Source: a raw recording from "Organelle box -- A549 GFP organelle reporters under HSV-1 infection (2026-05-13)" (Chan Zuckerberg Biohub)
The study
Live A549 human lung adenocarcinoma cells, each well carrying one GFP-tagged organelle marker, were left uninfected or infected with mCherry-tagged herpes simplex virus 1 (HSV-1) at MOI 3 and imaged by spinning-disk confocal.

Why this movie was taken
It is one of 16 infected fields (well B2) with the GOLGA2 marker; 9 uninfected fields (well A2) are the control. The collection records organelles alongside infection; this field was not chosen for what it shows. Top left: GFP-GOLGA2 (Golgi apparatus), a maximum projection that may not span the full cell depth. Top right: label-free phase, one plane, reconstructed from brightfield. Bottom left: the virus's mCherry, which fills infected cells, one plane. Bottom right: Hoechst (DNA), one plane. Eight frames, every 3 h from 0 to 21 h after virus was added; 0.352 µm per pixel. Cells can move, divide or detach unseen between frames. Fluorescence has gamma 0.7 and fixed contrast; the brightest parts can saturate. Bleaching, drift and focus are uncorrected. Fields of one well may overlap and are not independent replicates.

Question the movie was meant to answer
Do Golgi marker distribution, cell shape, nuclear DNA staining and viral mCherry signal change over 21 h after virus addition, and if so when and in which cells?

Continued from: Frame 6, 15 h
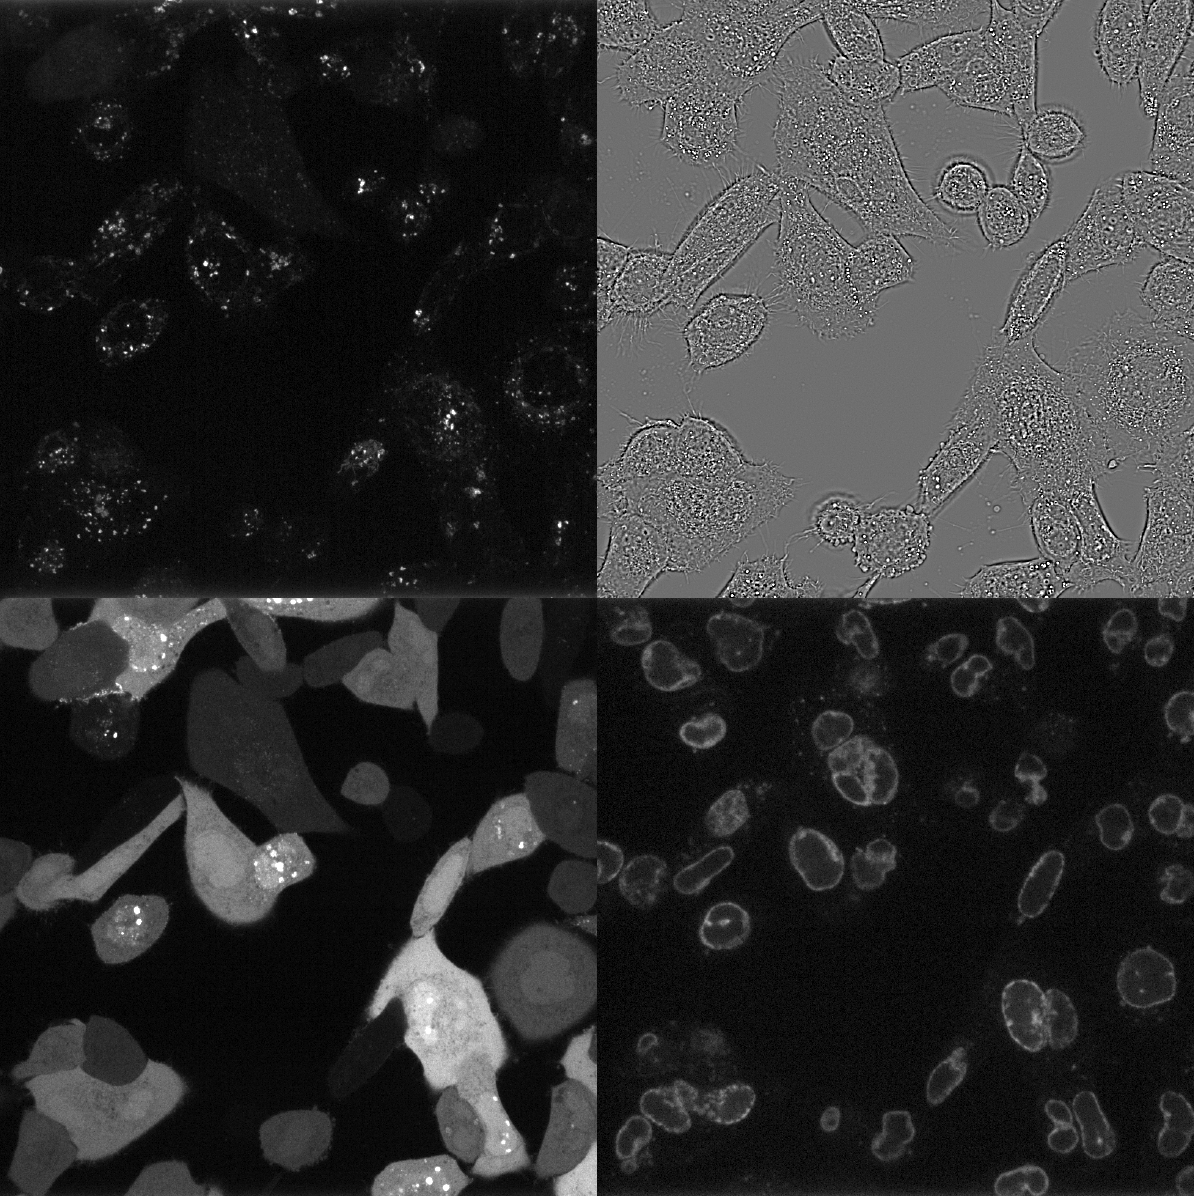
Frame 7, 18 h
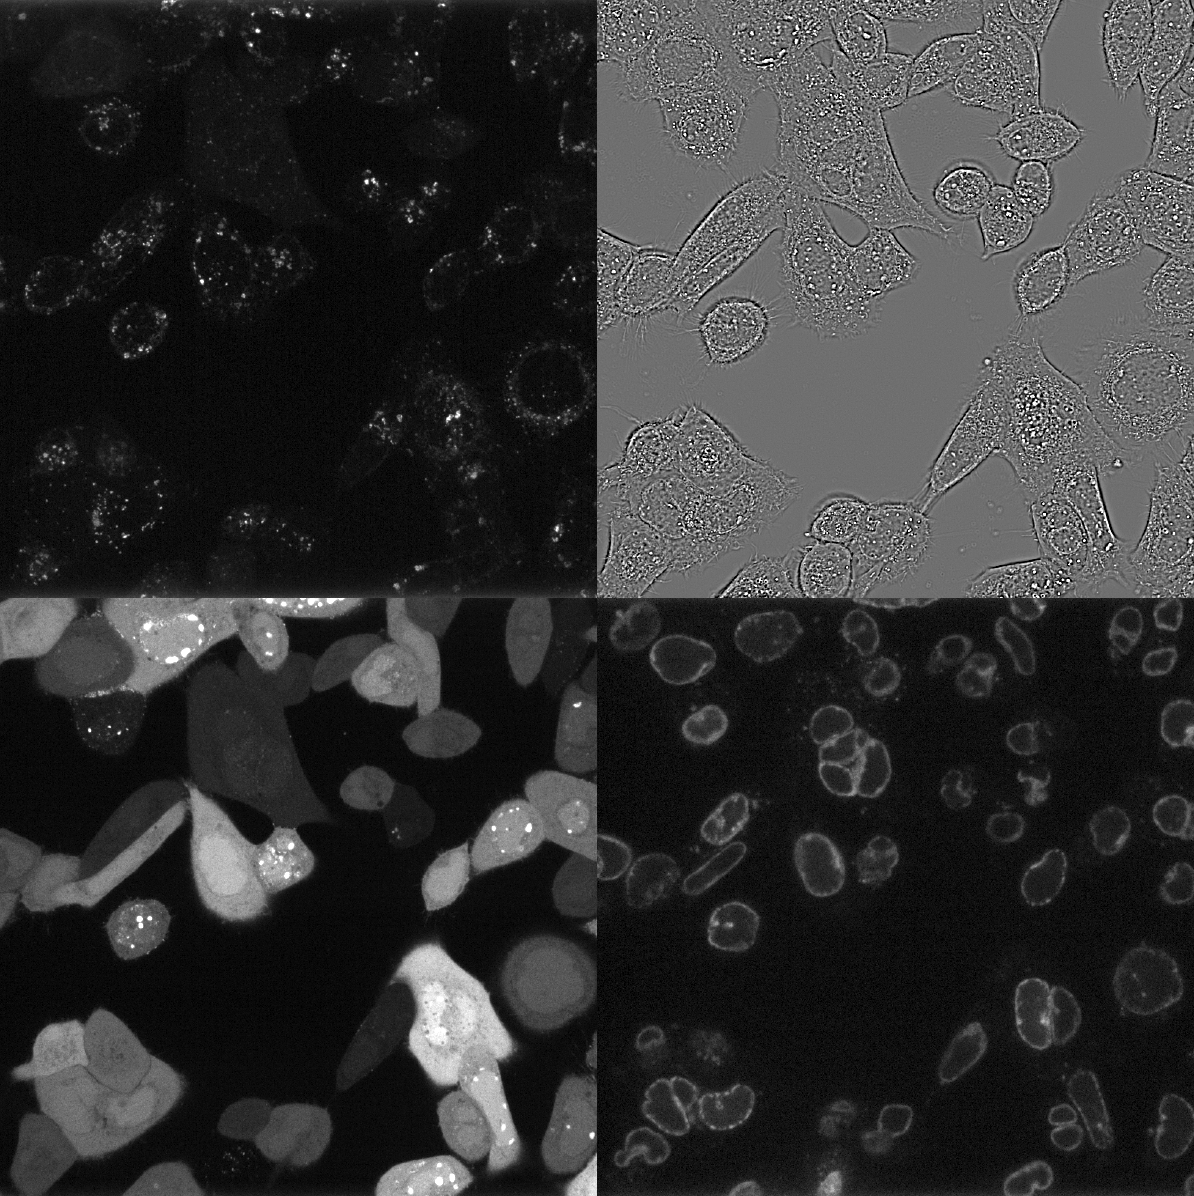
Infection is now deepening within cells more than recruiting new ones. mCherry-positive nuclei increasingly carry discrete bright bodies: in the upper-left cell they have enlarged and ring the nuclear edge, and in an expresser right of the gap they also sit near the rim, while its formerly dim neighbour has brightened and gained spots. These could be coalescing viral assemblies or aggregated reporter at the edge of replication compartments.

The spindle cell beside the brightest one, whose DNA was already rimmed at 15 h, now loosens its tight GOLGA2 cluster as its still-weak mCherry rises about threefold; chromatin changed before the Golgi here. The elongated left-island cell does the reverse: its GOLGA2 had scattered while its chromatin was textured, and only now does its nucleus gain a rim. In the large upper-middle cell, four separate nuclei are packed together with sharp chromatin rims, while mCherry stays even, weak and almost unchanged. Reporter level is thus a poor clock for remodelling, especially where cytoplasms have merged.

The left-island cell with nuclear spots rounds further, with GOLGA2 puncta encircling its nucleus. Yet a rounded cell at the gap has respread while gaining mCherry, so rounding here is not always terminal.

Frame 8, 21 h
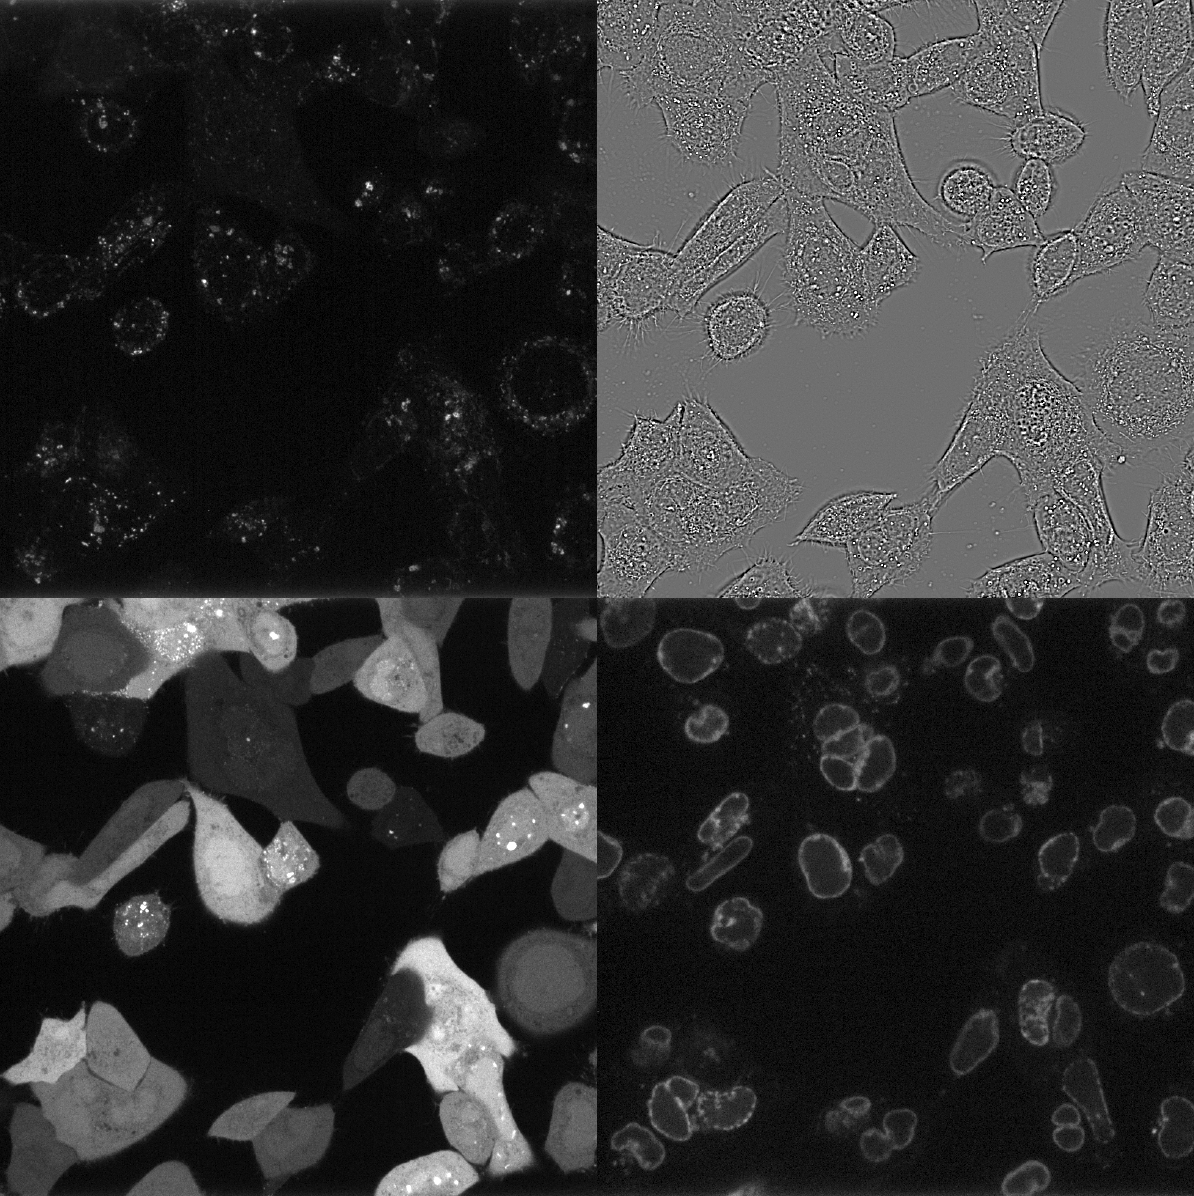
The most advanced cells are now losing nuclear order. In the upper-left cell, the ring of large mCherry bodies has given way to many fine granules and a few larger spots, and its DNA rim has turned mottled; the bodies are therefore not simply growing and coalescing. In the brightest cell the sharp mCherry nuclear outline blurs while chromatin of one of its two nuclei breaks into clumps. Late lamina and envelope disruption could explain both, though a focal shift could contribute. The rounded left-island cell also has more, smaller spots and lumpier DNA, yet remains attached.

Late starters keep catching up: the spindle cell brightens modestly, and a lower-middle cell brightens while changing from rounded to spread. The large upper-middle cell keeps its four crowded, rimmed nuclei and weak, even mCherry.

GOLGA2 is mostly dispersed or dim, with some clumps persisting. Bright GOLGA2 signal is now about a third of its 0 h value, whereas uninfected cells imaged the same way keep both their signal and compact ribbons, so this is Golgi breakdown or marker loss during infection rather than bleaching. Nearly all nuclei of the field are still present and most cells remain attached, so within 21 h Golgi and chromatin remodelling clearly outpace cell loss. Nuclear number has not grown, however, while uninfected fields gained nuclei and filled their gaps.

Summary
HSV-1 converts the nucleus into a viral DNA factory and the secretory pathway into an envelopment route. At 0 h most of these A549 cells held compact, juxtanuclear GOLGA2 and textured chromatin, without mCherry. A faint haze in one cell at 3 h became clear expression by 6 h. Expression then spread asynchronously, from about 4 of 39 nuclei lying in clearly positive cells at 6 h, to 15 of 37 at 9 h, 26 of 38 at 12 h and nearly all by 15 h. Late entry, slow expression or secondary infection could explain the stragglers.

Infected cells also appear to fuse. Between 3 and 6 h two pairs of neighbours came to share one mCherry outline, and the large upper-middle cell went from two nuclei to four between 6 and 15 h.

Chromatin rims around dim interiors, consistent with viral replication compartments, appeared from 6–9 h and became more common through 21 h. GOLGA2 dispersed over the same period, and its bright signal fell to about a third. Islands loosened from 6 h; some cells rounded while others respread. By 21 h chromatin was clumped or mottled in some advanced cells, yet most stayed attached: remodelling came well before substantial cell loss.

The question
Largely answered. All four features change. mCherry rises from 6 h, at different times in different cells. GOLGA2 goes from compact at 0 h to punctate in most cells by 12–15 h, and Hoechst texture gives way to rims. Two uninfected fields, imaged the same way, keep compact GOLGA2 at undiminished brightness and show few rims, while another infected field of this well repeats both changes; infection, not bleaching, is therefore the likely cause. General Hoechst dimming is not: it is about as large in uninfected cells. Uninfected fields fill their gaps and gain nuclei, whereas infected cells retract from 6 h without a rise in nuclear number. Shape alone discriminates poorly, because mCherry-negative cells also round, at least one probably in mitosis. The order varies: a spindle cell had a chromatin rim at 15 h before its Golgi loosened, an elongated left-island cell scattered its Golgi first, and the brightest cell kept clumped GOLGA2 until after 9 h. Single planes, 3 h gaps and one well per condition limit finer timing.

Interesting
1. Probable cell fusion. In the brightest cell, two nuclei with separate Golgi at 3 h share one mCherry outline and one GOLGA2 cluster at 6 h; the upper-middle cell gathers four nuclei, and its own two gain rims only after a small, already rimmed nucleus joins. Mutations in four HSV-1 genes can make neighbouring cells fuse (PMC5962101); whether this virus carries any is unknown. Fusion would dilute reporter and could explain weak mCherry beside remodelled nuclei. Confidence is moderate to high that cytoplasm is shared; membrane labelling, cytoplasmic dye mixing and faster three-dimensional imaging would test it against overlap or engulfment.

2. Nuclear mCherry bodies do not simply follow brightness. The left-island cell has large bodies by 9 h, while a teardrop-shaped neighbour that becomes brighter stays mostly diffuse through 21 h. This could reflect infection stage or reporter aggregation. The difference is clear in this plane, its meaning uncertain; capsid staining and correlative electron microscopy would help.

3. The large right-hand cell's nucleus widens from about 18 to 29 µm by 21 h, and its GOLGA2 ring expands with it. In Vero cells, mean nuclear volume was about 50% larger at 12 h of infection than in uninfected cells (PMC6832731), so replication compartments may enlarge this nucleus, but flattening or focus could contribute. Confidence is moderate; three-dimensional nuclear volumes in infected, uninfected and replication-blocked cells would decide.

